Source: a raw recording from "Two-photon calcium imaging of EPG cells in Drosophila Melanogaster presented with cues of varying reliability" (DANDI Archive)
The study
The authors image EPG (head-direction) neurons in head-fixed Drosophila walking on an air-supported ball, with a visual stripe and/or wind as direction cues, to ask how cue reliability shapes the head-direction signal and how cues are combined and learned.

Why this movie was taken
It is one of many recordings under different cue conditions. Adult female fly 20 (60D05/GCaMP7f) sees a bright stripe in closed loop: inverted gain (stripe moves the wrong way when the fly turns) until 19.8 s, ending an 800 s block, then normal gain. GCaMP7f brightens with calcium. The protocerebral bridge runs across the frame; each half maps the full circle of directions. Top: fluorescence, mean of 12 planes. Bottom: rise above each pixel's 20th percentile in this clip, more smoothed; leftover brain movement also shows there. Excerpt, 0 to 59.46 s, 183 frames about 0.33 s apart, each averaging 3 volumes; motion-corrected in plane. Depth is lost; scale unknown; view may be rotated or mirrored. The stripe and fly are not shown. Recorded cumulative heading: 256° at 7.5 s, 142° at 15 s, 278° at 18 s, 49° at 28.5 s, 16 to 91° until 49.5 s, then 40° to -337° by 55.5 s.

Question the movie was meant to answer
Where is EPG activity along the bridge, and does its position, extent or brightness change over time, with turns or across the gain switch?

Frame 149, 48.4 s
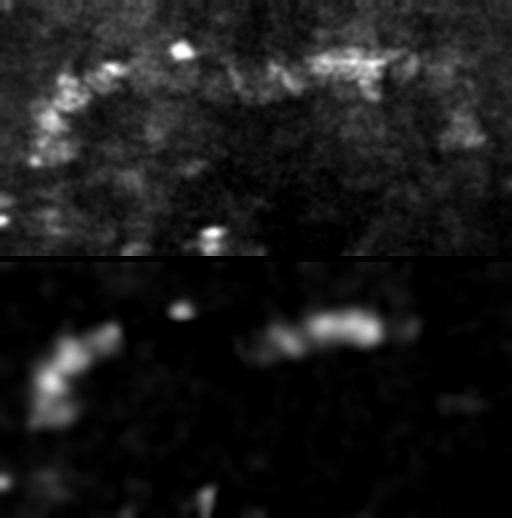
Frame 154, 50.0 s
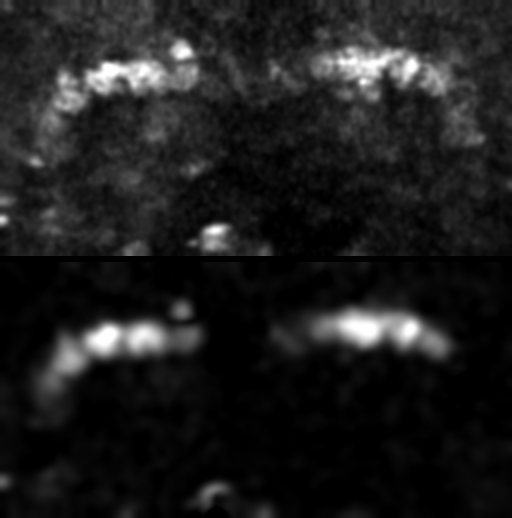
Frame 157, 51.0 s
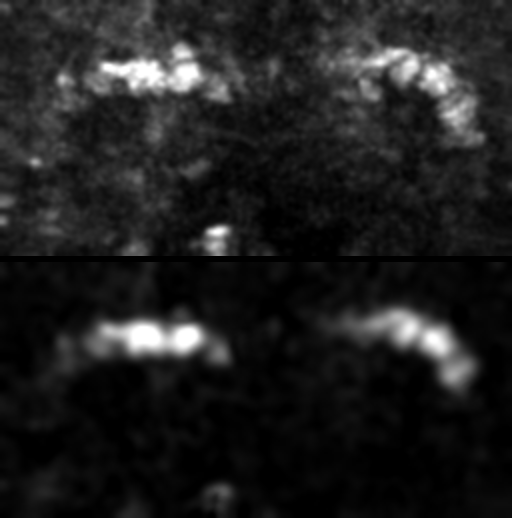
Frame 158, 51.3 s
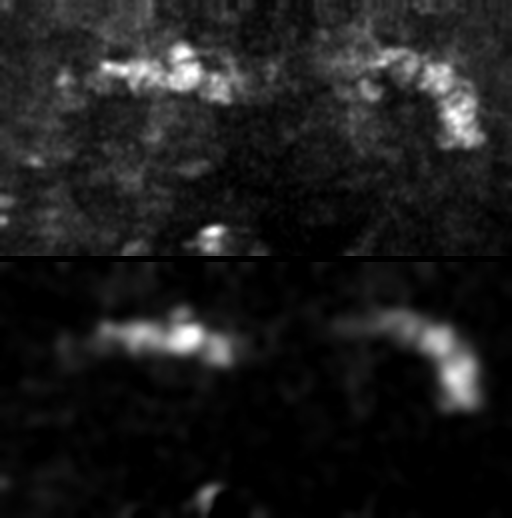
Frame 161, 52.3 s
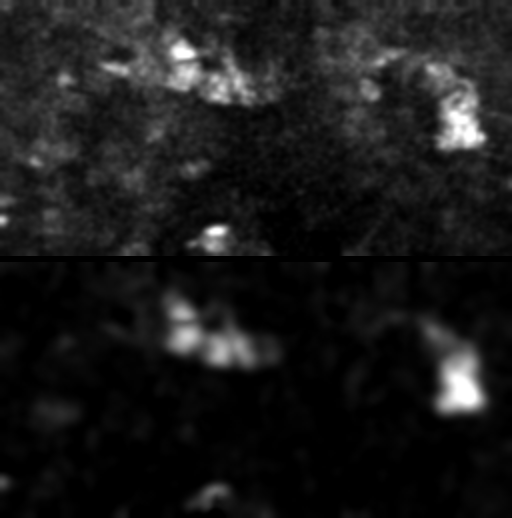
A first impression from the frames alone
The compass runs ahead and broadens before the fly's largest turn, in the same direction. Seen: from 44.8 to 48.4 s the bump moves about 135° forward while heading falls only about 40°. From 48.4 to 49.7 s it creeps on and broadens to about five glomeruli in the left copy with heading nearly flat. The big heading fall, in the same direction, is recorded only after 49.5 s; once under way the bump trails it. Inference: this lead could be drift, unrecorded small turns, or an internal signal preceding the turn, such as motor-related input through PEN. Known fly steering circuits compare the compass with a goal, so a shifted bump might also help trigger the turn.

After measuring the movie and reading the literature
Compass slipped before one turn, no general lead
Before one large turn the fly's compass activity slid further than the fly had turned and became wider, but in three other flies it did neither reliably before their four large turns, so the slide looks like ordinary slippage and not a forecast.

The first question is whether the compass generally shifts or widens before a turn. It does not in this sample. Using only bump data up to the last pre-turn heading sample, 4 of 7 large-turn onsets from 4 flies show a shift toward the coming turn (mean 11°, p = 0.13); without the event reported here it is 3 of 6, mean 2°. Width before these turns is not raised (p = 0.90). Full-rate heading, stripe position and walking speed, needed for a decisive test, are not in the files.

What is seen in this one event is real. The fly's compass is a bump of EPG activity that moves opposite to the fly's turns. From 44.8 to 48.4 s it advanced 131° while recorded heading fell 40°, with both bridge halves agreeing. It crept on about 20° and widened from a usual 120° to 160° on average. Recorded heading fell sharply only after 49.5 s.

Its size needs care. The start was a trough after a 78° backward slide; from before that slide the net advance is 53°. The excess over the last 3 s is 64° at zero lag, within the largest of 138 quiet windows (81°), and 88° or 110° at lags of 0.25 or 0.5 s, above all of them. Those later alignments also make the mean lead over 7 onsets significant, which counts against my reading; but they may include the turn's own start and rest on two events in this fly, one under inverted gain, when the bump hardly followed heading.

Most of the shift was not a temporary lead. Offset between bump and heading was 18-46° earlier, 112° just before the turn and 77-86° after. Similar widening occurred at 8.5-12.3 s, ending about 2.7 s before an 83° turn, and at 55.5-57 s with no large turn recorded after it.

Averaging three volumes and 12 planes could blur a moving bump, but the bump was nearly still at its widest and speed hardly predicts width (r 0.15). Motion in depth cannot be excluded. Clip-based baselines could alter width, but not the 131-135° displacement.

The best explanation is an offset slip, partly a rebound, followed by an unrelated turn. Recovery after the gain switch may contribute; cause and mechanism are untested. The nearest opened paper, PMC5440168, found P-EN spikes following rotation by about 123 ms. The source paper studies offset stability and width; I found no pre-turn analysis in the passages read. What is left as new is one unreplicated event.

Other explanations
1. Internal or motor-related signal anticipating the turn (about 7%). For: order and direction in 1 event; largest excess. Against: 3 of 6 other onsets positive at zero lag, width not raised; most of the offset shift persists; fly P-EN spikes follow rotation by about 123 ms (PMC5440168). Mechanism untested.
2. The shifted bump triggers the turn by goal comparison (about 5%). For: EPG and goal signals drive steering (PMC10881393, PMC10881397). Against: correcting a small slip should bring the bump back; it went on about 340° and ended near its shifted position. Goal unknown; not testable here.
3. Timing or heading error (about 12%): 1.5-s heading sampling, clock offset, or missed ball rotation. For: the size of the excess changes with lag. Against: step correlation is best at zero lag over the clip (r -0.86). Cumulative heading means hidden turns cannot supply net excess (inference); ball-tracking failure is not excluded.
4. Phase or width artefact from normalisation, plane averaging or 3-volume averaging (about 6%). Against: both halves agree, raw and normalised weights give 135 and 131°; bump speed hardly predicts width (r 0.15). Motion in depth cannot be checked.

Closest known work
Nearest: PMC5440168 (opened in passages). Same: asks whether compass-circuit activity precedes turns, and its model heading drifts from true heading. Differs: P-EN spikes, which follow rotation by about 123 ms. It mentions cockroach central-complex firing that regularly preceded locomotor changes.
PMC12321575 (opened in passages): same dataset; offset and width as measures of compass quality; no turn-triggered analysis found.
PMC10881393 (opened in passages): cites an EPG lag of about 200 ms; LAL PFL3 asymmetry leads turning by about 100 ms. Differs: steering cells.
PMC10881397 (opened in passages): PFL2/PFL3 changes precede steering after imposed jumps. Differs: imposed jumps, other cells.
PMC10060160 (abstract only): drift and reorientation of head-direction neurons.
Left as new: one unreplicated event, a slip and broadening of about one to three seconds before a turn.

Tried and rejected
- Clock shift, -2 to +2 s: best near zero, 0 to 0.2 s in the turn.
- General lead: tested at three lags and three turn thresholds. Zero lag: none significant (p 0.07 to 0.37). Lags 0.25 and 0.5 s: significant at most thresholds (not at 45°, 0.25 s), but never after removing this event and inverted gain (p 0.16 or more). Onsets following a recent change of 50° or more were excluded, which drops the 105° turn at 6 s.
- Width before turns: not raised at any threshold (p 0.84 or more).
- Repeated frames, saturation: absent or small.
- In-plane motion: a check on one bright spot gave up to about 4.5 enlarged pixels and is unreliable, but a glomerulus spans about 33.
- Open-loop movie: no heading relation at zero lag (r 0.02), so not used.
- Searches: nothing closer found.
- Not runnable here: full-rate heading, stripe position, walking speed, depth motion.

